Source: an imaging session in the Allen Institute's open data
# A motor cortex neuron that earned water easily and then would not stop

A mouse in this session could pull a water spout to its mouth by activating one neuron in its motor cortex. That part was easy, and it succeeded on its first 51 trials. The hard part was a second rule, that the neuron had to fall quiet before the next trial could begin. After more than a third of the rewards, the cell paused for a few seconds and then began a train of bursts, about one every 1.3 seconds, that lasted up to half a minute. The resulting long waits took up 30% of the session, more than all the time spent fetching the spout.

The neighbouring cells offer clues. The controlling neuron fired near the head of a sequence that ran through the circuit whenever the mouse began to drink. Its bursts between trials were faintly shared by a few other cells, and they tended to follow rewards on which the later stages of the sequence had been weak. A light that the rig commanded between trials may also have contributed.

## The circuit and the task

Layer 2/3 of motor cortex combines sensory and other long-range input with local recurrent excitation, and passes the result to the deeper layers that command movement. A brain-computer interface gives one of its cells, the conditioned neuron, a direct effect on the world. In this task, mice typically raise that neuron's activity within tens of trials while most neighbours change little (Daie and colleagues, 2026, bioRxiv preprint).

Here the mouse was a 109-day-old male whose excitatory neurons made the calcium indicator GCaMP6s. Twenty-four hand-picked regions, treated here as cells, were imaged 19 times a second in primary motor cortex, 125 µm deep, near the top of layer 2/3. About five minutes of rest preceded 77 trials lasting 17.5 minutes. Signals are given as ΔF/F, the percentage rise of fluorescence above baseline. Timings of firing are inferred from those rises.

After a sound cue, the neuron had ten seconds to move the spout 6 mm. The spout advanced whenever fluorescence exceeded a fixed threshold, initially only about 25% above baseline, and the first lick after its arrival released water. Replaying the neuron's trace through the control rule reproduced the spout's travel times (correlation 0.99), which confirms both the cell's identity and the timing.

After each trial the rig commanded a blue light for 1.1 to 8.4 seconds, longer when the previous trial and its wait had been long. The rig's log calls this photostimulation, and the mouse had been injected with an unidentified virus, so it may have been an optogenetic manipulation. Its target is not recorded. The rig paused one more second, then waited for the neuron to stay below threshold for half a second.

## 1. The neuron had control from the start, and fired hardest after it had won

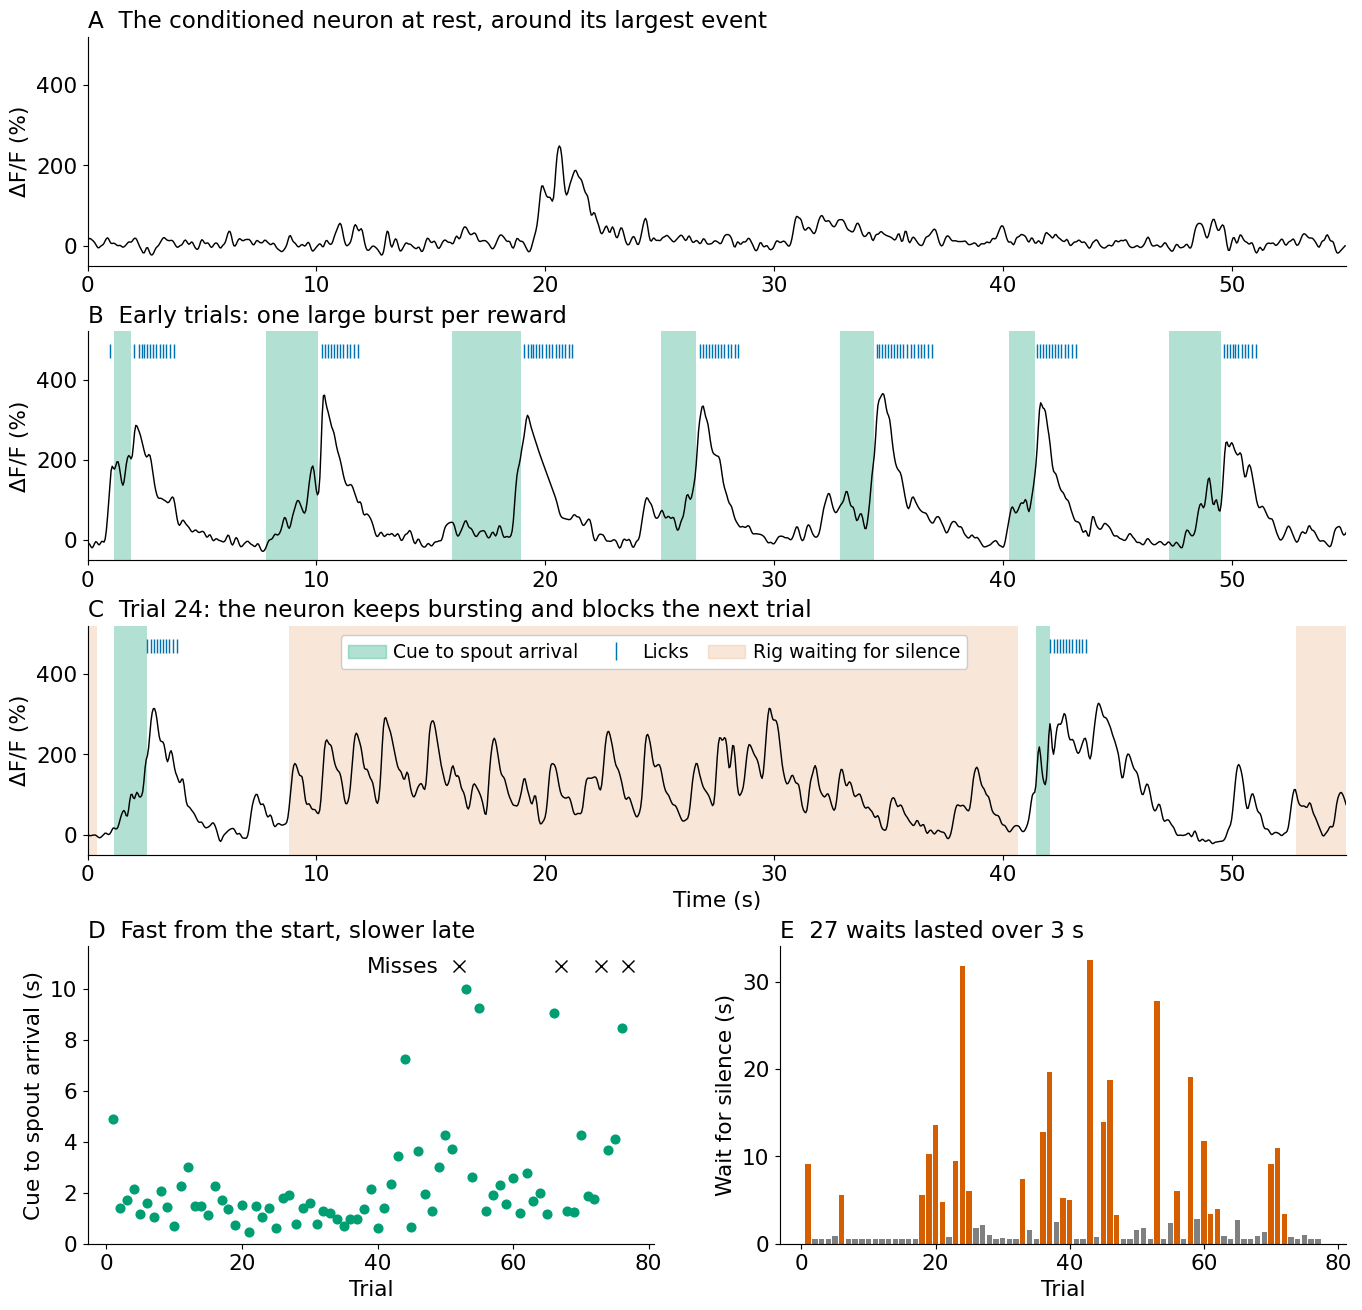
At rest the conditioned neuron produced about one large transient a minute, counting those above 100% ΔF/F. In the task it produced eleven. Its resting activity would have delivered the spout in only 11% of ten-second windows, or 29% with a generous allowance for changes in brightness. The mouse achieved 73 of 77 trials, or 95%.

Little of this was acquired during the session. The response just after reward was about 300% on the very first trial and showed no trend afterwards. The median time from cue to arrival did shorten, from 1.5 seconds in the first 20 trials to 1.1 in the next 20 (p = 0.01). Yet rewards fell from 5.9 to 4.5 a minute over those same trials, because the waits grew.

Most of the neuron's output moved nothing. Its fluorescence peaked after the spout had arrived on all 73 successes, typically 0.3 seconds after the rewarded lick. A slow indicator explains only part of that delay, since inferred firing in the 0.6 seconds after arrival was twice that in the preceding second. No such surge followed when the same amount of activity built up between trials. After the surge, firing dropped by more than 90% while the mouse went on licking. Only 10% of the cell's total control signal fell between cue and arrival, whereas 45% fell between the end of the light and the next trial. Those periods filled 20% and 47% of the session.

The neuron therefore seems tied to meeting the spout and starting to lick. Probably the mouse recruited it through an action it already had, with the approaching spout exciting the cell and the cell speeding the spout. Whether earlier training had shaped this particular neuron is unknown.

## 2. Between trials it burst in a loose rhythm

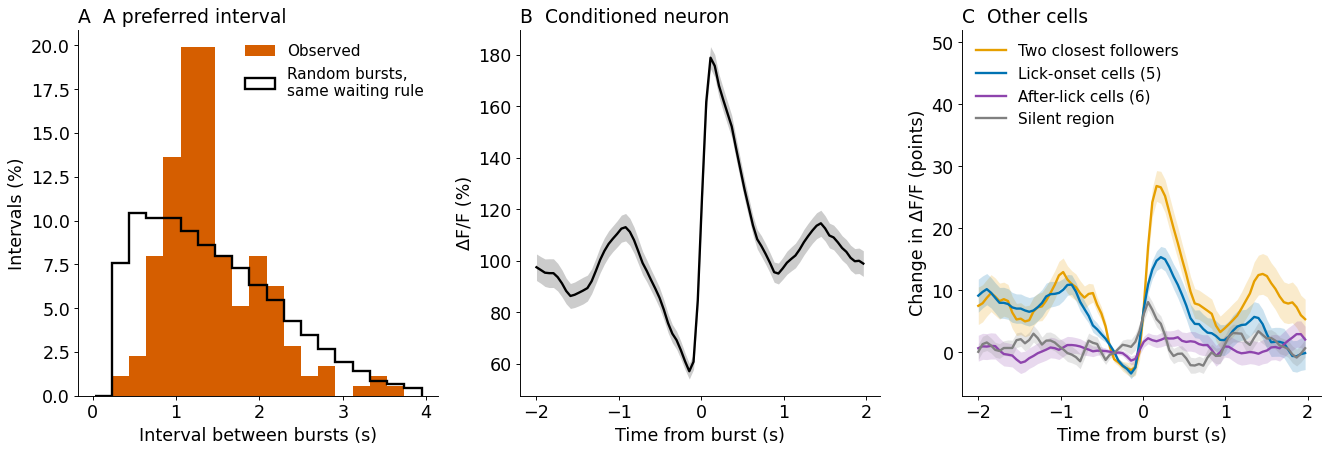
The wait for silence exceeded three seconds after 27 trials, all of them rewarded. These long waits had a median of 9 seconds and a maximum of 32. They were rare at first, following 2 of the first 17 trials and 25 of the remaining 60. The activity in them was fully usable: had a trial been running, it would typically have delivered the spout in 1.2 seconds.

The waits contained 203 separate bursts, each rising in about 0.2 seconds to a median peak near 170%, half the height of the reward response. The median interval was 1.29 seconds and was similar in the two halves of the session.

Some regularity is imposed by the rule itself, because a long gap ends the wait, but the bursts were more regular than that. Of all intervals, 59% lay between 0.9 and 1.7 seconds, against 34% for random bursts subject to the same rule. The coefficient of variation, the spread of intervals relative to their mean, was 0.40 against 0.58. Short gaps were scarce: 6% of intervals were under 0.7 seconds, against 21% by chance. That contrast narrowed when smaller bursts were counted, with up to 17% of intervals then falling below 0.7 seconds. The cell had a preferred spacing for its large bursts but was a poor clock.

Licking the spout did not drive the bursts. It stayed within reach, yet the mouse touched it only five times in 338 seconds of trains. The brain moved about a third as much as it did around reward, and measured displacement explained less than a tenth of the neuron's variance during the waits.

The blue light is harder to exclude. Firing rose when the light command ended, a little more than elapsed time predicted (p = 0.04). At matched times after reward, firing was about 40% lower with the light on, although that could be chance (p = 0.08). In 14 of the 47 trials with a burst before the next trial, the first burst came while the light was still on. The light may have damped the cell, but a simple rebound from it does not account for the trains.

Daie and colleagues reported that intervals between trials lengthen by about a second with learning, because elevated activity after reward delays the return below threshold. Here the delay had a different form. The reward response ended, and the neuron started again, typically about five seconds after the water.

## 3. A few other cells faintly shared the bursts

Five other cells fired sharply at the first lick. During the trains, these lick-onset cells rose in step with the conditioned neuron's bursts by an average of 15 percentage points of ΔF/F, only about 6% of their response to a real reward. The conditioned neuron, by comparison, reached about 40% of its own. Six cells that normally fired after licking rose by just 2 points.

A region with no large transients of its own also showed a brief 8-point blip. Part of the echo may therefore come from neuropil, the surrounding mesh of axons and dendrites, or from small movements. Two lick-onset cells clearly exceeded that level, at 20 and 25 points, while the other three rose by only 9 to 13.

The two closest followers lay outside this group. Each rose by 27 points with the bursts, yet at reward they rose by less than 40, against about 270 for the lick-onset cells. A burst thus involved a partly different set of cells from the start of a drink.

The rhythm probably reaches the cell through a shared input and is unlikely to be a private oscillation of its membrane. My guess is that the mouse was repeating the act that usually brought the spout, perhaps a movement of the jaw or forelimb, about once every 1.3 seconds. Each attempt would be a false start, with no water to set off the rest of the sequence. No video was available to check this, and a slow rhythm generated within the brain remains possible.

## 4. A drink passed through three groups of cells

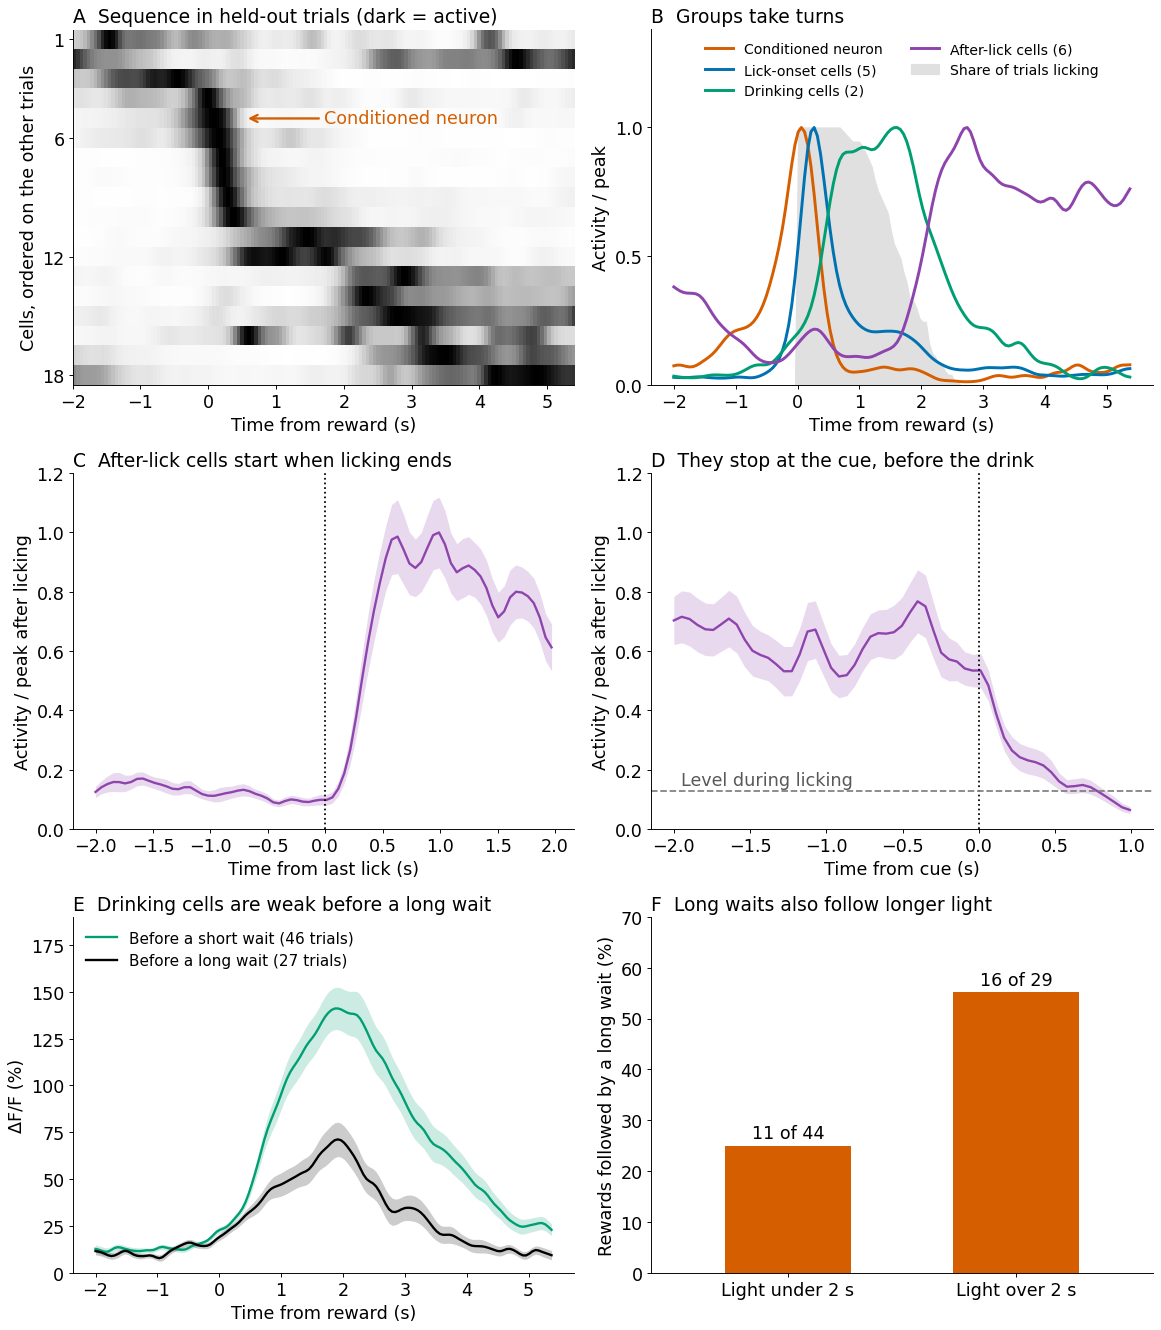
Of the 23 cells that produced large transients in the task, 18 were locked to reward more tightly than shuffled timing allowed. Sixteen remained so when only large transients were counted, a stricter test that the silent region could not pass. Peak times repeated between alternate trials to within a median of 0.2 seconds.

A drink was a bout of about 12 licks at seven per second, lasting a median of 1.65 seconds. The conditioned neuron ramped up beforehand and its firing peaked at the first lick. The five lick-onset cells peaked 0.1 to 0.3 seconds after that lick, and four of them responded on 86 to 96% of rewards. Two drinking cells then took over and stayed active through the bout, more strongly when it held more licks (rank correlation 0.49). Last came six after-lick cells, which as a group stayed active for several seconds. The remaining four locked cells fired during the approach or on occasional trials.

This patch of cortex marked the beginning, middle and aftermath of drinking with different cells. It probably receives a changing mix of motor commands and sensation from the mouth. Arrival, tongue contact and water came within about a tenth of a second of each other, so the lick-onset cells could be responding to any of them. The order of firing does not show that one group drives the next.

## 5. Six cells filled the gap between the last lick and the next cue

The after-lick cells were six times more active in the two seconds following a bout than during it. They waited for the tongue to stop. Of 212 onsets detected from one second after reward onward, only 14 came before the last lick, against 31 when bout lengths were shuffled. Typical delays after that lick ranged from 0.5 to 1.9 seconds, depending on the cell. In four of the six, onset moved later as the bout grew longer, by 0.7 to 1.2 seconds per extra second of licking. The light, which always began 2.25 seconds after reward, fits less well: a third of the onsets preceded it, and on the four unrewarded trials it recruited almost nothing.

The start of the next trial switched them off. Within a second of the cue, which sounded just after the spout withdrew, the group's firing fell by 75%, and all six cells shared in the fall. Elapsed time does not explain this. Six to seven seconds after a reward, the group was little more than a quarter as active if the next cue had sounded as if it had not. During the spout's approach the cells were already as quiet as during the drink, so their silence did not begin with drinking. They were also nearly silent at rest.

Unlike the dependable lick-onset cells, each after-lick cell took part in only 37 to 63% of trials. They may accompany an optional act, such as mouth cleaning or a shift of posture, that the new trial interrupts. Alternatively they may hold the circuit ready for that trial. Daie and colleagues describe a population pattern that rises after reward and persists until the trial starts, and liken it to preparation for movement. Signals for the ends of lick bouts are also known elsewhere in the motor system: cerebellar Purkinje cells ramp before bouts start and before they stop (Gaffield, Sauerbrei and Christie, 2022, eLife).

## 6. A weak finish to the drink foretold a train

The circuit differed seconds before a train began. On rewards followed by a long wait, the two drinking cells reached only 42% of the activity they showed before short waits. The after-lick cells reached about half. The drink itself was slightly shorter, with a median of 11 licks against 13.

Activity of the other 23 regions in the first 3.3 seconds after reward predicted a long wait in held-out blocks of trials with a score of 0.80, where 0.5 is chance and 1 is perfect. The first 1.5 seconds, before any light, did equally well, and only this shorter window beat every time-shifted control, none of which exceeded 0.67. The conditioned neuron's own reward response predicted nothing, scoring 0.46.

The rig's timing probably mattered too. Its check for silence typically began about five seconds after the water, just when the neuron tended to restart, and a longer light pushed the check later. Long waits followed 16 of 29 lights lasting over two seconds, but only 11 of 44 shorter ones. Because a long wait lengthened the next light, the rig could help one train beget another. Removing what could be explained by light duration, lick count, travel time and trial number lowered the prediction to 0.62 (p = 0.07), or about 0.7 for the shorter window.

The after-lick cells and the conditioned neuron were only weakly opposed from trial to trial (correlation −0.20, not significant), which gives little support to direct inhibition between them. Nor was there much sign of a state lasting many trials, since activity in the two seconds before reward predicted nothing. My guess is that the difference arises during each drink. Sometimes the mouse finishes and settles, and sometimes it breaks off and resumes trying, which under this task's rule postpones the water.

## 7. Around a steady conditioned neuron, the circuit kept changing

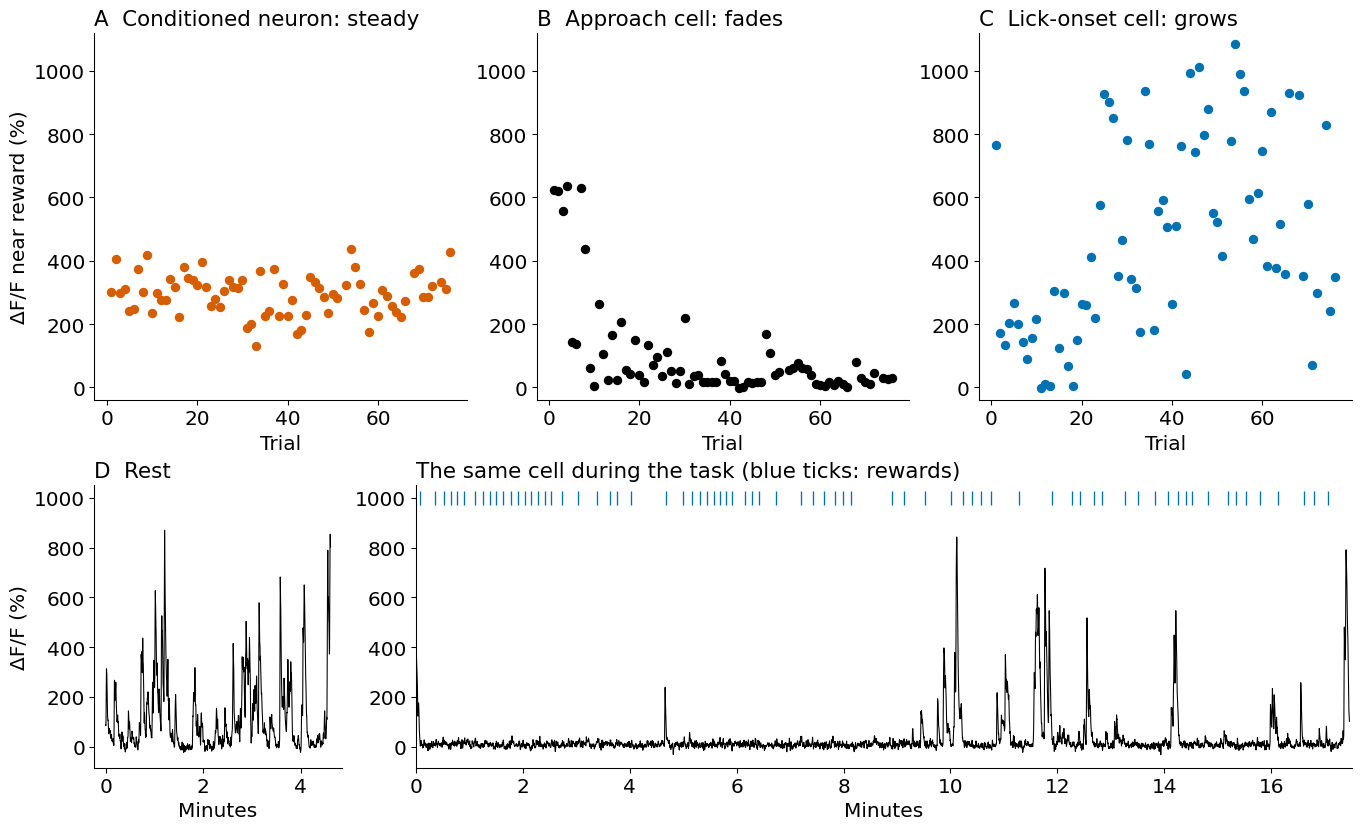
At rest this population was very sparse. The median cell produced 0.2 large transients a minute, and eight produced none. In the task the median rose to 3.0 a minute, and 18 of the 24 cells increased. On average 0.7 cells were above 100% ΔF/F at any moment of rest, against 5.7 in the second after reward and 2.3 during long waits. The task's 1,405 large transients had a median height of about 260% and a width of 1.4 seconds at half height. The top 1% exceeded 950%. Events this large very probably reflect bursts of spikes.

Some cells changed far more than the one being rewarded. A cell that fired during the spout's approach averaged 473% over the first eight trials and 45% after trial 18. It had not left the focal plane, since it still produced a transient above 300% in the second half of the session. A lick-onset cell went the other way, from 141% in trials 2 to 18 to 569% afterwards, at about the time trains became common. That cell had also responded strongly on the first trial and favoured short lick bouts, so a change in how the mouse drank is at least as plausible as synaptic plasticity. These are the most striking examples, picked after the fact.

The busiest cell at rest was shut off by the task. It was active for 38% of the rest period and for 0.2% of the first nine minutes following the first reward. It then returned, to 13%.

Its return roughly coincided with a decline in performance, although it stayed silent through three of the four misses. After trial 40 the median travel time rose to 2.6 seconds, counting misses as ten, and all four misses came after trial 51. During the misses the conditioned neuron produced no bursts at all and the population was nearly as quiet as at rest, with 0.9 cells active. Fluorescence dimmed by 14% over the session, which made the fixed threshold harder to reach, but correcting for this recovered only 0.4 to 0.8 seconds and rescued no miss. The circuit seems to have slipped intermittently back toward its resting state, perhaps as thirst or attention waned.

## What this session can support

These are results from one mouse on one day, with no light-free trials for comparison. The cells were chosen by the experimenter, so their proportions do not describe layer 2/3 as a whole. Their positions were unavailable, leaving the role of distance untested. No pair behaved like one cell recorded twice. The traces include neuropil, and the silent region varied by about 20 percentage points around reward, so small signals deserve caution. The main responses were roughly ten times larger and had different timings in different cells.

Within those limits, the session shows that a neuron can earn rewards reliably without being confined to the moments when it is useful. This neuron came on readily, apparently as part of the act of starting a drink. Firing brought water within a second or two, whereas firing between trials only delayed the next chance, and in 77 trials that cost did not eliminate the trains.

